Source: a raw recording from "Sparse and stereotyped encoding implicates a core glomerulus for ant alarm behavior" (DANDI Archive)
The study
The authors image odour-evoked calcium signals in the antennal lobe, the brain's first smell centre, of living clonal raider ants (Ooceraea biroi). They ask how alarm pheromones are represented across its glomeruli and how alike this is between individuals; general odorants and paraffin oil were also tested.

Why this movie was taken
It is one recording of many, here with a general odorant, undiluted isopropanol, given from 2.3 to 7.3 s. The ant is an adult worker, 98-104 days old, with GCaMP6s (brighter when calcium rises) in olfactory sensory neurons (ObirOrco-QF2, 15xQUAS-GCaMP6s). Two-photon imaging of the right antennal lobe; up is lateral, right is anterior, though the picture may be rotated or mirrored. Left panel: fluorescence, dim planes brightened. Right panel: largest rise among planes over the first two volumes, black 0% or less to white +211%; falls are not shown. Each frame is a maximum projection of 8 of 33 planes, 15 µm apart (35-140 µm deep), so depth is lost. 40 volumes, about 1.2 s apart, 0 to 47.18 s; 0.385 µm per pixel. Sideways shifts were cancelled plane by plane; depth drift and bleaching were not corrected, and movement can cause speckle, patches or bright edges on the right.

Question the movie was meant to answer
Does calcium in the sensory neuron axons change around the isopropanol stimulus, and if so where, when and for how long?

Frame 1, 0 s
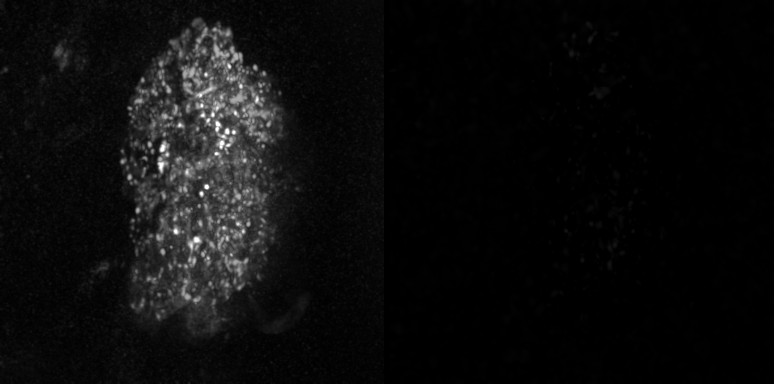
The sensory neurons at rest here have their cell bodies in the antenna and send axons into the right antennal lobe, where they end in glomeruli and contact projection and local neurons. From other work on insects, an odorant opens receptor channels built from a tuned odorant receptor plus Orco, and the resulting spikes open calcium channels in the axon terminals, triggering transmitter release. Axons with the same receptor generally converge on one glomerulus, so an odour becomes a spatial pattern; clonal raider ants have about 500 glomeruli. GCaMP6s, driven from the Orco promoter, reports calcium in these sensory axons, not in their targets.

The axons fill an elongated lobe against dark, largely unlabelled surrounding brain. Many bright puncta sit on a dimmer mesh, probably swollen terminals and axon bundles, though steady brightness also depends on GCaMP amount and cannot be read as activity. Isopropanol is still 2.3 s away, and the change map is almost black, with only faint flecks and one weak patch in the upper, lateral part. Because this volume helps define the baseline, that darkness is partly built in, and the flecks probably reflect noise, slight movement or small spontaneous changes. The test is whether undiluted isopropanol recruits particular glomeruli, and for how long.

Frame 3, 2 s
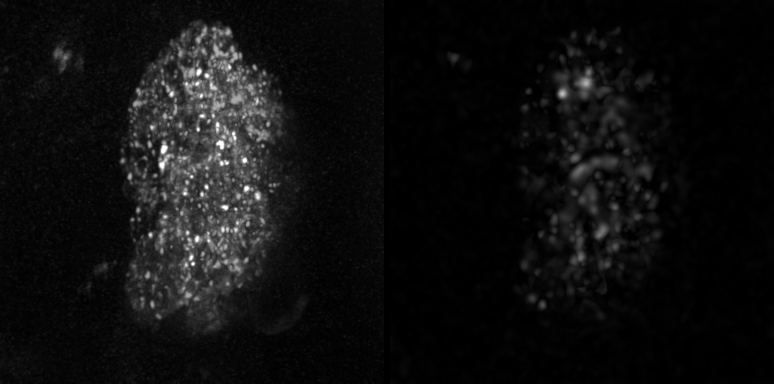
The lobe probably shifts in depth just as isopropanol arrives, so calcium changes cannot yet be separated from movement. This third volume begins at about 2.4 s, roughly 0.1 s after odour onset. In two other workers of similar age given the same odour, most compact rises first appear at about 4.8 s, so a widespread odour response this early is unlikely. Apparent rises are now scattered across much of the lobe, strongest in two small neighbouring spots, about 5 to 7 µm across, in the lateral part. These are the best candidates for axon terminals of responding sensory neurons, but the posterior one had already begun to brighten at 1.2 s, before the odour.

Much of the rest looks mechanical. The terminals themselves have rearranged in the lateral, middle and medial parts alike, and a labelled patch outside the lobe also rises. The curved band in mid-lobe was faintly present at about 1.2 s, so its appearance cannot be evoked; it is probably an axon bundle or glomerular border entering a neighbouring plane. A muscle-driven brain movement could cause this. A reaction to extra airflow is less likely if, as in a related protocol for this ant, stimulus air is rerouted through the odour vial and not added (PMC11265976).

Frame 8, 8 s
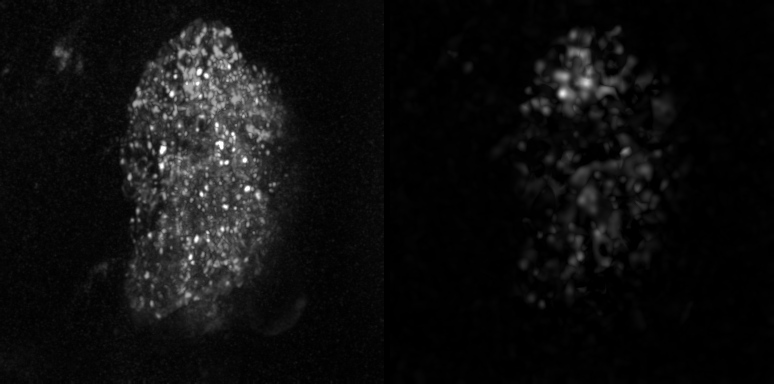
The sensory axons may be holding raised calcium in a cluster of lateral glomeruli, but tissue movement can explain most of it. The two candidate spots fall to about a third of their level or less at about 3.6 s, with isopropanol still flowing, return at about 4.8 s and are the strongest rises at about 8.5 s, over a second after odour offset. The return at 4.8 s fits the response onset in two other workers given the same odour. However, terminals under continuous odour should not lose their signal within one volume. The puncta around the spots also change with them: at 4.8 s they look more like their 2.4 s arrangement, and at 7.3 s, when the spots dim, more like that of 3.6 s. A shift in depth probably moves the spots out of the sampled planes and back, so their early rise at 2.4 s is weak evidence for a response.

The neighbours give mixed support. One patch beside the posterior spot rises with it at 4.8 s, but an anterior arc and patches nearer the lateral tip were already raised at 3.6 s, so the cluster does not respond as one. Persistence past offset could reflect lingering vapour or slow decay, since responses in those workers also outlast the odour. But the pre-odour curved band persists and fluctuates too, so a lasting depth offset could produce some or all of this pattern.

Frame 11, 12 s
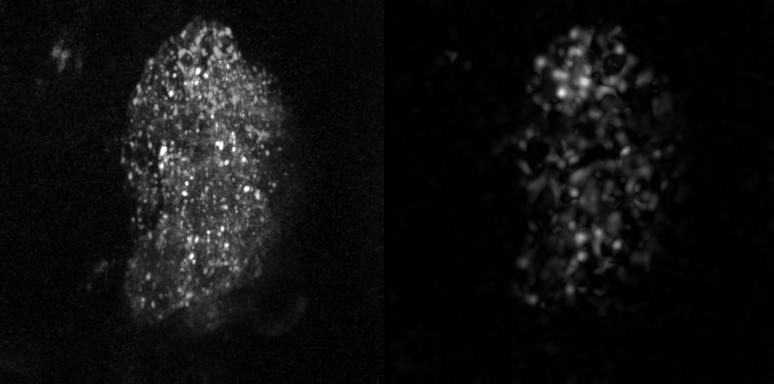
The sensory axons do not show a simple decay after isopropanol, and the lobe is probably still shifting in depth. The lateral cluster weakens at about 9.7 and 10.9 s, as expected if calcium were being cleared once the odour stopped at 7.3 s. But it brightens again at about 12.1 s, nearly 5 s after offset, without a second pulse.

That rebound is not confined to the cluster. Separate medial spots rise in the same volume, as do patches across mid-lobe and a labelled structure outside the lobe, while puncta and dark gaps change near the lateral tip. Tissue movement explains such a broad, simultaneous rise better than recruitment of isopropanol-tuned glomeruli. Residual vapour, or sensory terminals released from inhibition, could contribute but would not easily account for the signal outside the lobe.

The same lateral spots do keep reappearing, so a weak response there remains possible. However, their persistence now supports odour activation less than my last note suggested.

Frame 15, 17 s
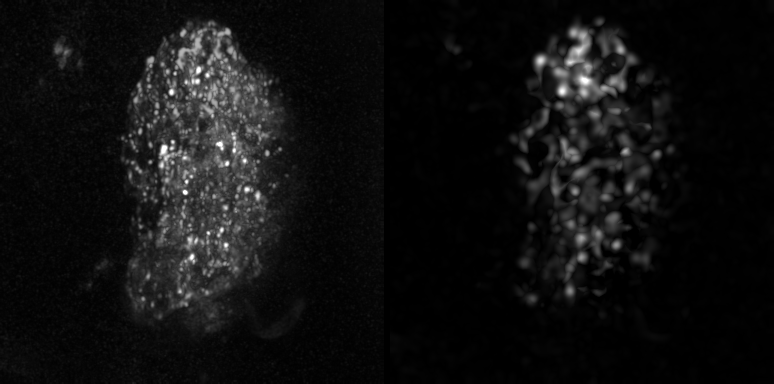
The lobe probably moved again, in one abrupt step, rather than its sensory axons answering isopropanol. The lateral cluster fades at about 13.3 and 14.5 s, then jumps within one volume to its strongest level of this interval at about 15.7 s, more than 8 s after offset, and largely holds at 16.9 s. Calcium left over from the odour should keep falling as pumps clear it from the terminals, so this second late rebound argues against slow decay.

The mid-lobe and medial spots dim and brighten together with the cluster. Thin branching strands also sharpen beside a dark gap in the posterior mid-lobe, probably axon bundles or glomerular borders entering the sampled planes. A lobe-wide spontaneous rise in axonal calcium is possible, but would not readily create these new outlines.

The lateral spots recur in nearly the same arrangement, as expected if the tissue shifts repeatedly between similar depths. Their recurrence therefore adds little evidence for isopropanol-tuned glomeruli.

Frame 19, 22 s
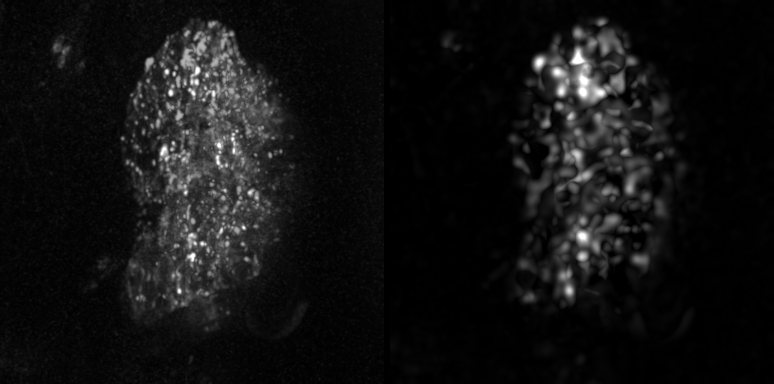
The lobe rests only briefly and then shifts in depth again, with no sign of a new odour response in its sensory axons. At 16.9 and 18.1 s the lateral cluster and mid-lobe bands keep almost the same pattern, but the cluster has dimmed by about a third at 19.4 s. By 20.6 s it has recovered while puncta are clearly rearranged. At 21.8 s, 14.5 s after isopropanol ended, it brightens sharply, along with a medial spot and many patches between them.

Calcium entering existing terminals should brighten them in place. Instead, the puncta themselves are rearranged: new groups appear in mid-lobe, others vanish, and the dark notch at the posterior edge deepens. A labelled patch outside the lobe, beyond its lateral half, rises in the same volume, which favours movement over axonal activity.

Spontaneous firing in some glomeruli could be hidden within this change. The lateral spots are now brighter than during the odour, so their strength cannot be taken as a measure of isopropanol response.

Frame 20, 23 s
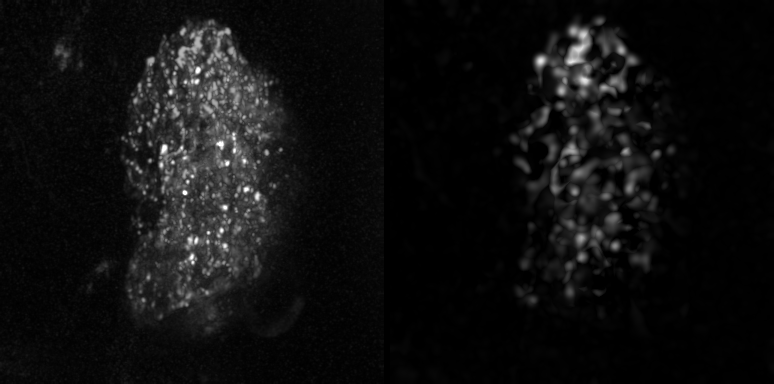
The lobe seems to slip back in depth to almost exactly where it lay at 19.4 s, ending the surge within a single volume. The strongest lateral spots dim sharply at about 23.0 s, as do the bright medial spot and the labelled patch outside the lobe. This is the largest rearrangement from one volume to the next so far.

The speed alone is not decisive. GCaMP6s can lose much of its signal in about a second, so pumps clearing calcium after a brief spontaneous burst in the sensory axons could dim the terminals this quickly. But the axons do not simply fade in place. A patch at the extreme lateral tip strengthens while the spots beside it weaken, and some puncta are replaced by others in mid-lobe. The resulting arrangement of puncta is nearly identical to that of 19.4 s, and the lateral spots and tip patch return close to their levels of that moment. Tissue moving out and back explains such a reversal better than calcium clearance.

Nothing here ties the change to isopropanol, which stopped nearly 16 s ago, though local spontaneous activity could still be hidden within it.

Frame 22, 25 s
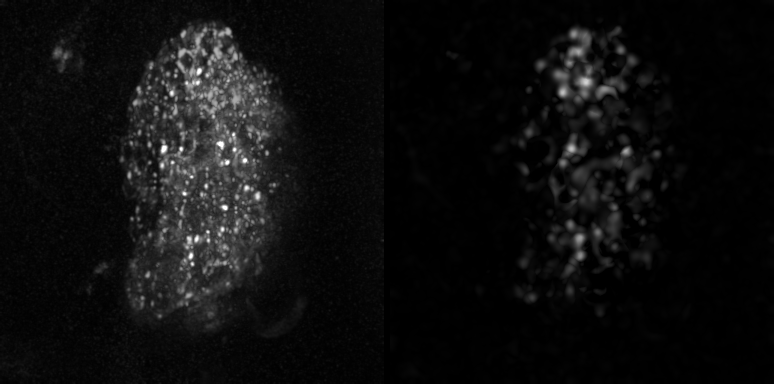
The lobe probably holds its depth for one volume and then slips again, nearer to where it started, so its sensory axons still show no separable calcium event. Apparent rises at about 24.2 s nearly match those at 23.0 s, then weaken across most of the lobe at about 25.4 s, 18 s after isopropanol ended. The patch at the lateral tip and the curved strands around the posterior dark gap lose most of their strength.

Calcium clearance alone would dim the terminals in place. Instead, the puncta rearrange, and their arrangement comes to resemble the first two volumes more closely than it did at 24.2 s. A dark-centred ring near the lateral tip, outlined since about 3.6 s, stays visible while the strands around it fade. It is also visible in the resting fluorescence, so it is probably a real structure, such as axons skirting a glomerulus.

A few spots in the lateral cluster and mid-lobe stay raised through this step. Slow activity in those axons is possible, as is a remaining depth offset; neither can be tied to the odour.

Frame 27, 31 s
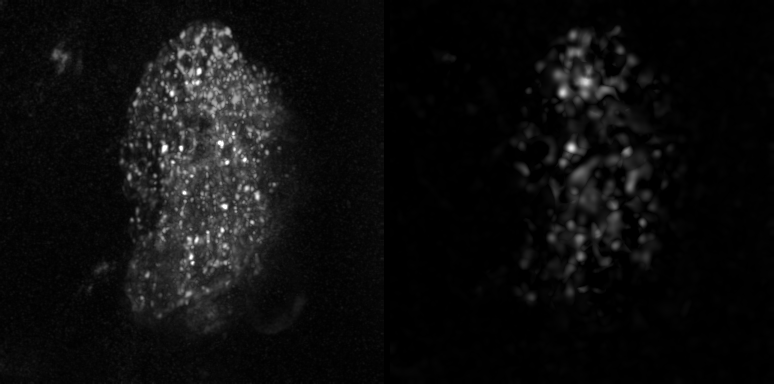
The lobe now rests for about six seconds, most likely at a depth slightly different from where it started, and its sensory axons show no new calcium event. From 25.4 to 31.5 s the lateral cluster, the mid-lobe bands and the dark-centred rings keep nearly the same arrangement, and the puncta largely stay in place. GCaMP6s would normally lose a transient signal within a few seconds, so a plateau this long needs either sustained firing or a fixed tissue offset. The offset explains the unchanging ring and band outlines more simply.

One spot in the posterior mid-lobe, beside a dark gap, strengthens gradually to about 30.2 s and then eases. This could be slow spontaneous activity in a few axons. However, medial spots, the gap's borders and a faint structure outside the lobe also rise at 30.2 s, so a small slip is at least as likely. Coming some 23 s after isopropanol ended, none of this can be tied to the odour.

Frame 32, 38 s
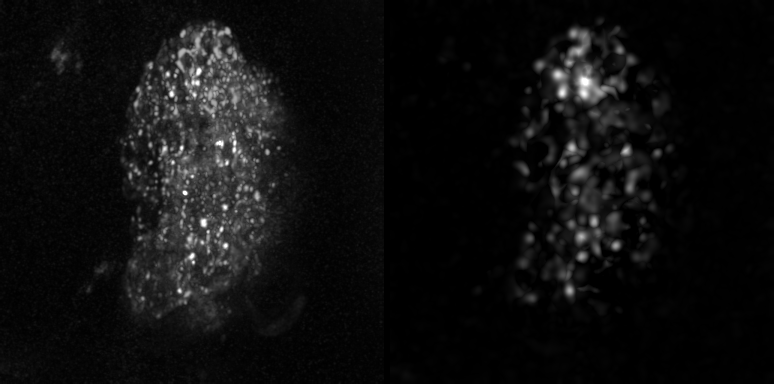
The lobe probably drifts slowly in depth here, with one small slip at about 32.7 s, while its lateral sensory axons brighten in a way that could include some real calcium. At 32.7 s a strand at the lateral tip about doubles for a single volume while the main lateral spots barely change. The cluster climbs from about 34 s to its strongest level of this interval at about 38 s. The curved bands and dark-centred rings beside it hold their places, so a contribution from spontaneous firing is possible.

Drift explains more. As the cluster climbs, the arrangement of puncta across the rest of the lobe moves steadily further from its starting pattern. The posterior mid-lobe spot, which I suggested might be slow activity, weakens as the cluster rises, and axon outlines around dark centres sharpen at the lateral tip, as if new tissue were entering the sampled planes.

One punctum in the medial half brightens by about 34 s, dims, then returns at 38 s among largely steady neighbours. That could be brief calcium entry in a single terminal, or a small swelling slipping between planes. About 30 s after isopropanol ended, neither change can be tied to the odour.

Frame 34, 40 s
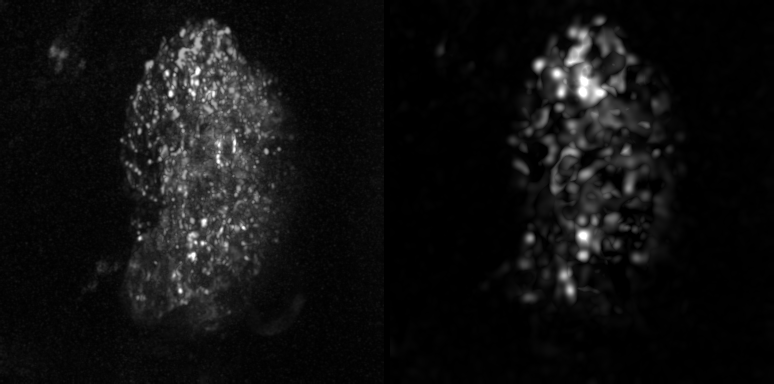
The lobe's slow drift gives way to another abrupt step in depth, so the continuing climb of its lateral sensory axons cannot be read as calcium alone. At about 38.7 s the lateral cluster brightens slightly while puncta and ring outlines stay almost in place. At about 39.9 s, within one volume, the lateral tip and the anterior side of the cluster strengthen, whereas the two spots that first appeared at odour onset do not. Terminals are replaced across mid-lobe, and the dark notch at the posterior edge, already open, deepens. A labelled patch outside the lobe also rises faintly, as in the earlier jumps.

One medial spot brightens sharply where it was already raised, as a burst of calcium entry in a few axons would look. However, its neighbours dim or change shape, and fine speckle beside it suggests tissue displacement, so the spot remains ambiguous.

The steady rise before the step probably reflects the same drift, which leaves little need for spontaneous firing there. With isopropanol gone for over 32 s, this is not an odour response.

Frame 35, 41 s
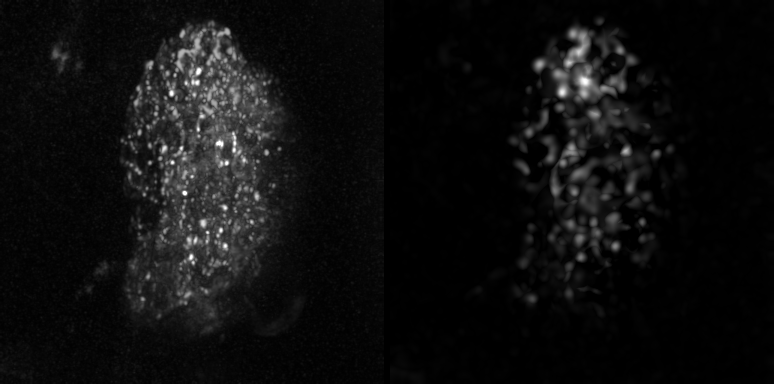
The lobe probably slips back to about the depth it held from 35 to 38 s, so the surge in its sensory axons ends within one volume, much as it did at 23 s. By about 41.1 s the anterior side of the lateral cluster has dimmed to less than half, while the two spots first seen at odour onset keep their strength. The labelled patch outside the lobe has faded with the surge.

The medial spot I left ambiguous loses most of its strength. Calcium clearance after a short burst could be that fast, but the speckle beside it disappears in the same volume and a scatter of separate, weaker spots takes its place, while different puncta become bright in mid-lobe. Tissue displacement now looks the likelier cause of that spot.

The puncta across the rest of the lobe now closely match their arrangement at 35 and 38 s, and the curved bands along the posterior edge hold their places. The lobe has therefore gone back to an earlier depth. Nearly 34 s after isopropanol ended, no odour-linked calcium change can be separated from this.

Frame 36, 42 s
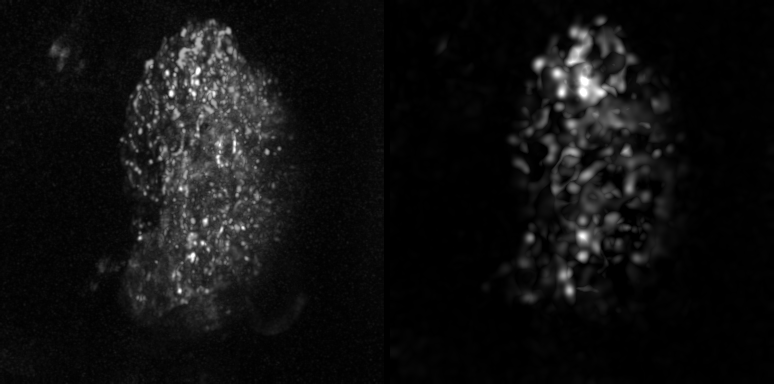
The lobe probably jumps back to the depth it held at about 39.9 s. By about 42.3 s the anterior spots of the lateral cluster have brightened together and partly merged, and the medial spot has returned beside patchy speckle. The dark notch at the posterior edge deepens, and the labelled patch outside the lobe rises faintly again. The arrangement of puncta across the lobe is almost the same as at 39.9 s.

Renewed calcium entry into the sensory axons could brighten both sites, but would not swap the puncta across mid-lobe or redraw the ring there, which changes from a thin strand into a closed outline. The medial spot's return with this whole set of changes favours displacement over a local burst.

These irregular jumps between similar depths would fit intermittent muscle contraction, for example around the oesophagus that passes through the insect brain, though no muscle is visible here. Isopropanol ended 35 s ago, so this is not an odour response.

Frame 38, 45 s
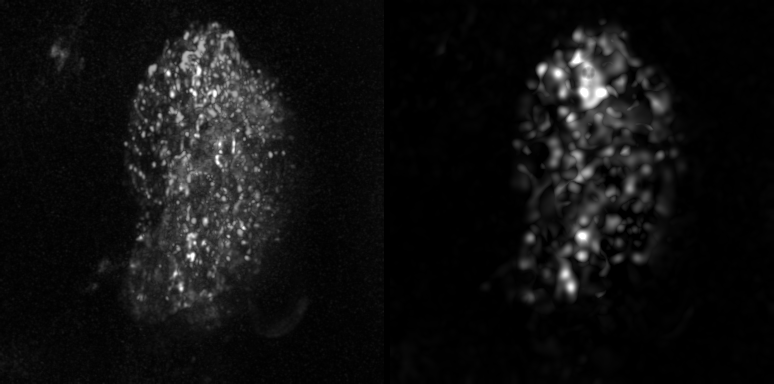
The lobe probably keeps shifting and deforming, so the strong lateral signal of this stretch cannot be read as calcium alone. Puncta are clearly rearranged at about 43.5 s although the lateral cluster as a whole holds its level. At about 44.8 s two spots on its anterior side and the axons between them brighten and merge, reaching the ceiling of the change map, while its two original spots weaken. A small dark-centred ring inside the cluster stays in place, as it would if calcium rose in axons around it.

The rest of the lobe does not change in one direction. Strands at the lateral tip fade over both volumes and a patch on the posterior edge nearly vanishes at 44.8 s, while a patch at the anterior edge strengthens, many puncta look stretched, and rises elsewhere grow moderately. Opposite changes at different edges suggest that the tissue is tilting or being squeezed, not only moving in depth. The main medial spot dims and returns within two volumes, as it has during earlier jumps.

Some spontaneous firing in the cluster remains possible, but isopropanol ended over 37 s ago and cannot plausibly be driving it.

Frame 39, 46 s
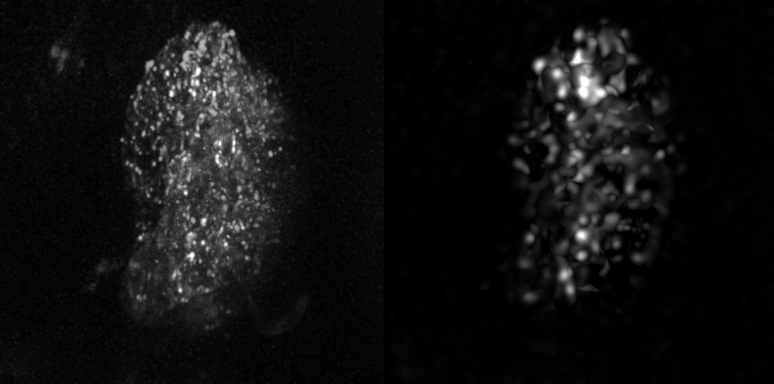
The lobe largely returns to the arrangement it had at about 43.5 s, while its lateral sensory axons keep most of their apparent calcium rise. By about 46.0 s the patch on the posterior edge has reappeared and the stretched puncta look rounder. The patch at the anterior edge, which had risen with the squeeze, has largely faded, so it was more likely displaced tissue than active terminals.

The lateral cluster does not fade with it, as sustained calcium in its axons would predict. However, the signal redistributes within it: the two original spots, one of them beside the small dark-centred ring, brighten while the neighbouring anterior spot shrinks. All three come back close to their levels at 43.5 s, as expected if the same tissue returns to the same place. The dark posterior gap stays open with curved outlines around it. The main medial spot also persists, but the one nearer the medial end dims.

Slow spontaneous firing in the cluster cannot be excluded. Almost 39 s after isopropanol ended, though, the axons have shown no rise that both follows the odour and stands clear of movement.

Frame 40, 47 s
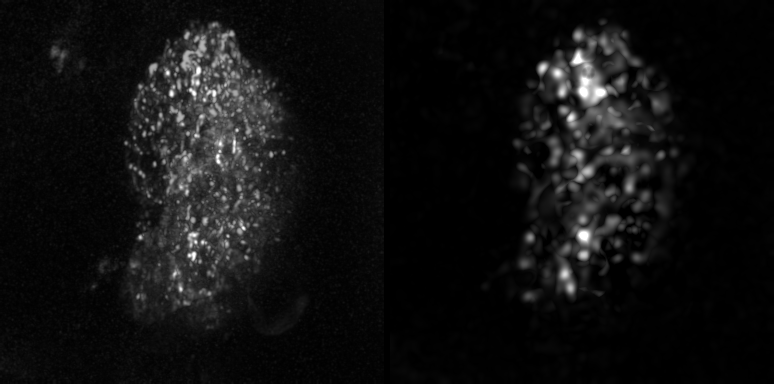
The lobe slips once more in this last volume, back to the arrangement of about 44.8 s, and its sensory axons end the recording with the lateral signal still raised. The cluster keeps its spots and the small dark-centred ring beside them. The patch on the posterior edge fades again and the one at the anterior edge partly returns, as they did at 44.8 s, so over the last four volumes the lobe has alternated between two positions. The main medial spot brightens a little in place, which could be a small calcium rise in those axons, but it was equally strong at 44.8 s.

Nearly 40 s after isopropanol ended, a lateral signal stronger than during the odour most likely reflects a lasting depth offset, perhaps with spontaneous firing. The recording therefore shows no separable isopropanol response. A weak one in the lateral glomeruli could be hidden by the movement that began around odour onset, so its absence is not proven either.

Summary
Sensory neurons in the antenna send axons to glomeruli in the antennal lobe, where odour-driven spikes should let calcium into the terminals and trigger transmitter release. GCaMP6s reports that calcium. At 0 s the axons show only faint flecks of change. Scattered apparent rises appear at about 2.4 s, as isopropanol begins, but terminals rearrange across the whole lobe, and a mid-lobe band was already present at 1.2 s. Two lateral spots nearly vanish at 3.6 s during odour, return at 4.8 s and outlast its end at 7.3 s. The lateral cluster then fades and rebounds at about 12, 15.7 and 21.8 s, with puncta replaced across the lobe. At 23.0 s the whole arrangement reverts to that of 19.4 s. A near-plateau from 25.4 to 31.5 s is followed by a slow lateral climb from 34 s, jumps out and back between 39.9 and 42.3 s, and alternation between two positions from 43.5 s to the end, with the cluster still raised. From volume to volume the cluster's brightness closely follows how far the rest of the lobe has moved from its starting pattern (correlation about 0.9). Repeated brain movement, leaving a lasting depth offset, explains this better than odour-evoked calcium.

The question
The movie does not answer the question clearly: apparent signal rises, but no calcium change can be tied to isopropanol. The best candidate is the lateral cluster from 4.8 to 8.5 s, because two other workers of similar age given the same odour first show most of their compact rises at about 4.8 s. The 2.4 s rise is earlier than that and coincides with movement. The loss at 3.6 s, with odour still flowing, and the later rebounds come with changes in the surrounding puncta. Late brightness alone would not exclude a response: in this same ant, an alarm pheromone (6-methyl-5-hepten-2-one) trial shows one compact patch about 11 µm across, rising in place and lasting to the end. Nothing so isolated and stable appears here, whereas a similar lateral cluster brightens, with similar rearrangement, in the same ant's 4-methyl-3-hexanol trial. No response duration can be given. A weak lateral response could be hidden, and falls are not displayed, so absence is not shown. A weak response would not be surprising, since 48% isopropanol evokes a far smaller whole-lobe response at 60 days than at 15 to 20 days (PMC11265976).

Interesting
1. The lobe jumps between a few similar depths, with the first clear shift near odour onset. This could be muscle contraction, perhaps a reaction to the odour. I am confident of movement, but not of its cause. Filming the mouthparts during odour and paraffin oil trials, with a calcium-insensitive marker in the same axons, would test it.

2. The lateral cluster climbs gradually from about 34 to 38 s while nearby rings stay in place. It rises somewhat more than the rest of the lobe does, so spontaneous firing may add to drift, but my confidence is low, since the lobe's pattern drifts at the same time. Recordings without odour, corrected with the same marker, before and after cutting the antennal nerve would separate them.

3. A dark-centred ring near the lateral tip is visible both in the change map and in the resting fluorescence from about 3.6 s, so displacement alone did not draw it. Sensory axons may end mainly around glomerular rims, as in honeybees, leaving cores to other neurons. My confidence is moderate for this ring and low for the others. Fixed lobes stained for synapses and GCaMP would show where the axons end.

